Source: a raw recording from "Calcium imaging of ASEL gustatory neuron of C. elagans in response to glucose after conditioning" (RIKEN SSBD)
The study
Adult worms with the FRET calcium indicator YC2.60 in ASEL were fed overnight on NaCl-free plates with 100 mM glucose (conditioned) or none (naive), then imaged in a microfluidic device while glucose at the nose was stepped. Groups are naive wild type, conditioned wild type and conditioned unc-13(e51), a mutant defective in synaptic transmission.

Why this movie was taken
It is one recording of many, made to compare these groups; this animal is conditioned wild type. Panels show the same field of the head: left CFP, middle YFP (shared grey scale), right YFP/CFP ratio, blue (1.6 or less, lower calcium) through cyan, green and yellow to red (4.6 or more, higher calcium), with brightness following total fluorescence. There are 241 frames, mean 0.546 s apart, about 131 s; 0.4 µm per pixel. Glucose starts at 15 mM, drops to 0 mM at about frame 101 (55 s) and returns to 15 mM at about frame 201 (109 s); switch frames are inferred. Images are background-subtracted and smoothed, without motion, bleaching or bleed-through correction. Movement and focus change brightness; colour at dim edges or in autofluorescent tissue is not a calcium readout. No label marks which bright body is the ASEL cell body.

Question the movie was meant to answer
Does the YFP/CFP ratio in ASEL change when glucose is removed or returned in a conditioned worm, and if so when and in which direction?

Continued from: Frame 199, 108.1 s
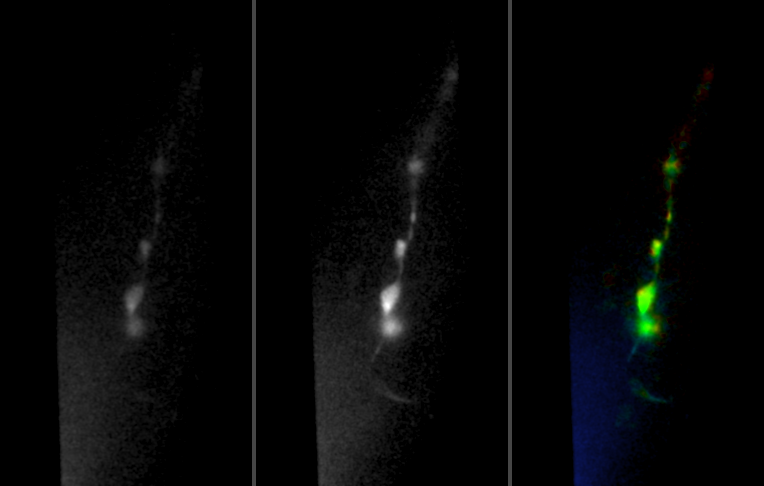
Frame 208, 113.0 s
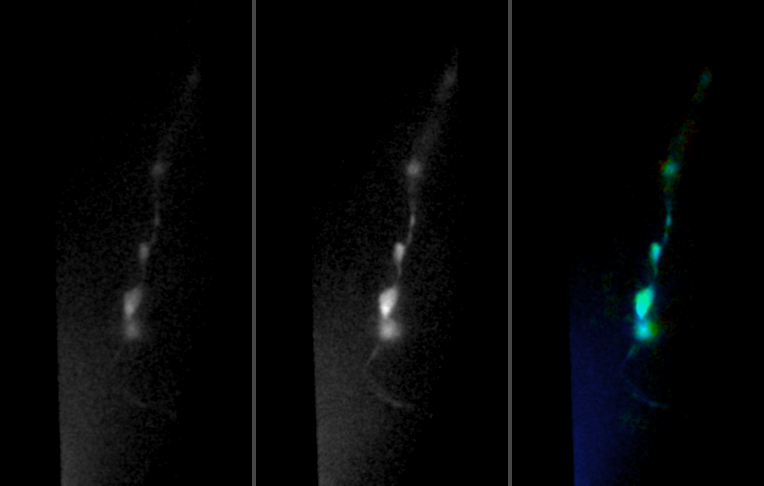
ASEL's calcium falls to a low level within a few seconds of the inferred glucose return, the opposite direction to its response to removal. The front body's ratio first rebounds modestly at 109.2 s, is back to its earlier level by 110.3 s, then drops in almost every frame to 2.6 by 113.0 s, well below its 3.4 at 108.1 s. The small body, dendrite and rear body's centre fall together. CFP brightens by about a quarter over this fall while YFP dims slightly, as calcium release from YC2.60 predicts.

Restored glucose probably reduces depolarising drive, letting calcium channels close while pumps clear calcium; direct sensing or inhibitory input could do this. The rebound may be a new cycle cut short, although high-ratio edges suggest some CFP-YFP mismatch.

So far the fall only matches the deepest trough without glucose, at 93.9 s, so depth alone does not yet separate a response from another cycle ending. The head, which had moved forward by 3–4 µm just before the switch, slips back about 2 µm and the curved process sharpens, so focus may contribute. Whether the ratio keeps falling and the cycling stays suppressed is the remaining test.

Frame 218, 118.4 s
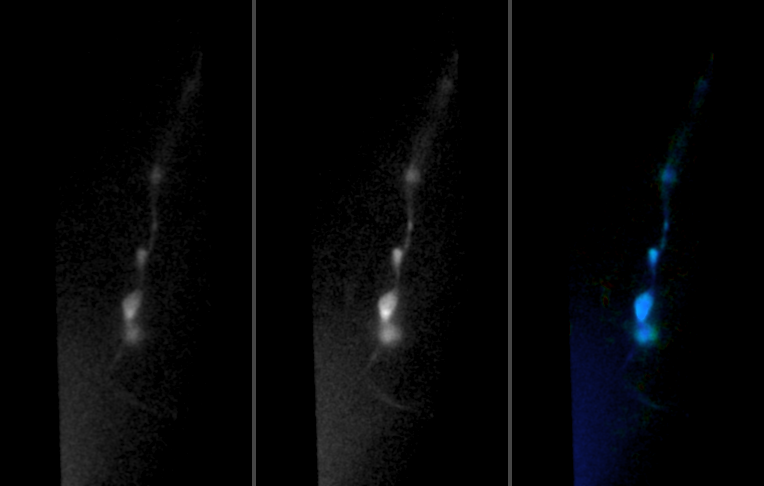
ASEL's calcium keeps falling with glucose back at 15 mM, and no new cycle interrupts it. The front body's ratio drops quickly to about 116.8 s, then more slowly to about 2.0 at 118.4 s, near the low end of the scale and a third below its level at the start of the movie. This is also clearly below every trough seen without glucose. The small body, the rear body's centre and the dendrite decline with it. CFP brightens while YFP dims slightly, as calcium release from YC2.60 predicts.

The slowing decline, with a time constant of a few seconds, fits pumps and exchangers clearing calcium after most entry has stopped. Ending below the starting level suggests that returned glucose does more than remove the excitatory drive: it may also suppress resting entry, through hyperpolarisation of ASEL or inhibitory input. Bleaching is an unlikely cause, because CFP gains as YFP loses.

The head creeps back by less than 2 µm through this interval rather than jumping, so focus could shade the fall, but movement does not predict the opposite CFP and YFP changes. This strengthens the case for a glucose-return response, although one trial cannot exclude coincidence.

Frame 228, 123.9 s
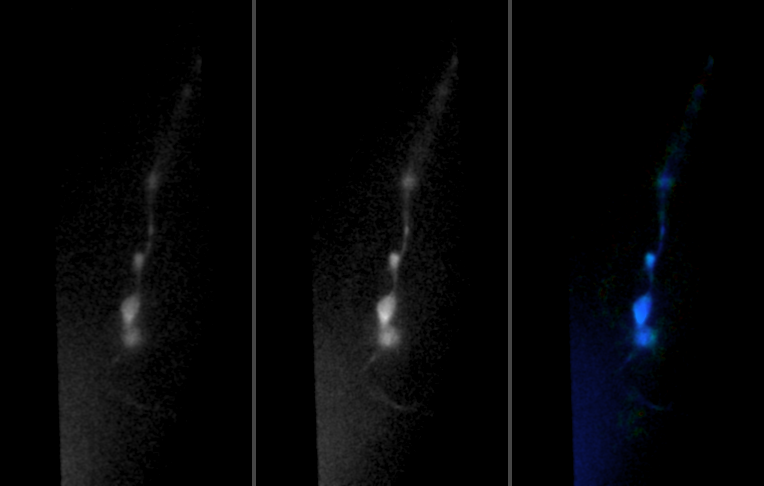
ASEL remains at low calcium with glucose back at 15 mM. The front body's ratio goes on easing, ever more slowly, from about 2.0 at 118.4 s to 1.9 by 121.2 s and 1.8 by 123.4 s. The small body, dendrite and rear body's centre also end low. Calcium entry is probably minimal now, with pumps bringing calcium toward a new, lower level.

No new elevation has appeared for over 13 s since the brief rebound, whereas troughs without glucose lasted only a few seconds. This favours suppression of the cycling by returned glucose, through direct sensing or inhibitory input, over an ordinary pause.

The final decline is less secure as calcium: YFP dims while CFP does not clearly brighten, and the head creeps back about a micron, so bleaching or focus may contribute.

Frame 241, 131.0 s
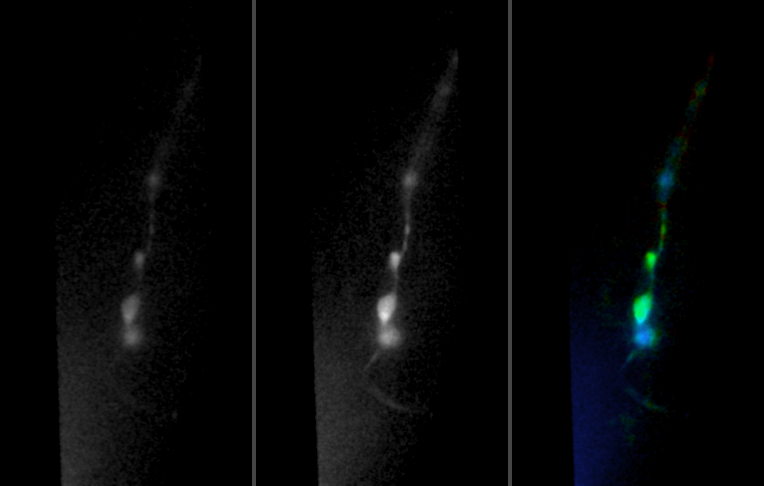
ASEL's calcium rises abruptly at the end of the recording with glucose still at 15 mM, so the quiet state after glucose return was temporary in this animal. The front body's ratio stays low, creeping only from about 1.9 to 1.96 by 129.9 s, then jumps to 2.2 and 2.7 in the last two frames, with the small body and dendrite. CFP dims while YFP brightens, as greater energy transfer predicts. The head also moves forward between 1 and 2 µm in that second, so motion may contribute, but it does not by itself explain opposite channel changes. The curved process fades in CFP yet strengthens in YFP, which hints that calcium rises in the axon too, though it is dim.

The abrupt jump would fit depolarisation reaching the threshold of voltage-gated calcium channels, as suppression wears off or excitatory input returns; in other work ASEL's depolarisation is all-or-none and regenerative (PMC6401061). The rear body and the forwardmost bead again rise little by the last frame, as they have lagged in earlier rises.

The lowest-calcium period lasted about 13 s. In this conditioned animal, ASEL rises on glucose removal and falls after return, but the recording ends before showing whether this new rise is spontaneous activity like that before removal or renewed large cycling.

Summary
ASEL samples chemicals through a ciliated dendrite; depolarisation opens calcium channels, pumps clear the calcium, and YC2.60 reports the balance as YFP/CFP. In 15 mM glucose this conditioned worm's neuron fluctuated modestly around a ratio of 3, with one slow excursion at about 11–27 s, part of it coinciding with a head displacement. At glucose removal the front body (the soma candidate) went from 3.2 to 4.0 within one frame and to 4.8 by 58.4 s, with the small body and dendrite, while CFP fell and YFP rose. It relaxed to 2.8 by 73 s, but further large elevations followed at 0 mM: about 75–84 s, a shorter one near 87 s, and about 95–108 s. Removal thus put the neuron into a raised but interrupted state rather than causing one transient. After glucose returned at about 109 s, a small rebound gave way to a fall to about 2.0 by 118 s and 1.9 thereafter, well below the starting level. ASEL stayed quiet until an abrupt partial rise at 131.0 s. Direct glucose sensing, synaptic or peptide input, and adaptation could all shape this pattern.

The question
Yes: the ratio rises on removal and falls after return. The rise begins within about half a second of the inferred switch and is mostly complete within the next second or so (frames 101–106, 54.6–57.3 s), with opposite CFP and YFP changes and little movement. The fall is less secure in this movie alone. ASEL was already declining from 102 to 108 s (frames 188–199), rebounded at 109.2 s, then dropped from frame 203 to 218 (110.3–118.4 s). Its depth, below every earlier trough, and the absence of large cycles until 131 s favour a response. Three other conditioned wild-type recordings checked alongside it rise at the same step and fall at the return to below their starting level, without a comparable decline beforehand, which makes coincidence unlikely. One naive and one unc-13 recording also rise on removal, so the rise itself does not appear to require conditioning or normal synaptic release. The naive response decays while glucose is absent, and the unc-13 ratio starts falling some seconds before the inferred return. With so few animals and inferred switch times, neither the effect of conditioning nor the sensory source is established.

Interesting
1. Large elevations recurred without a new step (about 75–108 s). The other three conditioned wild-type recordings held a steadier plateau, so the deep troughs look particular to this animal: a long drive, intermittently interrupted, is as good a reading as a rhythm. I am confident of the recurrence, not of its cause. In NaCl responses ASEL's depolarisation is all-or-none and needs EGL-19 calcium channels (PMC6401061), so a regenerative state switching off and on is possible. Longer removals, constant-glucose controls, egl-19 knockdown in ASEL, and unc-13 and unc-31 mutants would test this.

2. Calcium fell below its starting level after return, then jumped at 131.0 s. Glucose may actively suppress resting entry before adaptation releases it. Bleaching is an unlikely cause of the low floor: when the ratio came back to about 2.7 at the end, YFP was as bright as at the same ratio earlier. Voltage recording, longer imaging and osmotically matched non-sugar steps would help.

3. Compartments differed: the rear body rose less and about 0.5–1.6 s later than the front body, and the forwardmost bright bead on the dendrite tended to lag too and stayed low at 131.0 s while the front and small bodies rose. This could mean another labelled cell, or out-of-focus parts of ASEL with slower or contaminated signals, or rises starting near the soma rather than the cilium. The dim curved process follows the large swings, as an axon of the same cell would. Confidence is low. Confocal imaging with a second ASEL marker, and faster imaging along the dendrite, would distinguish these.

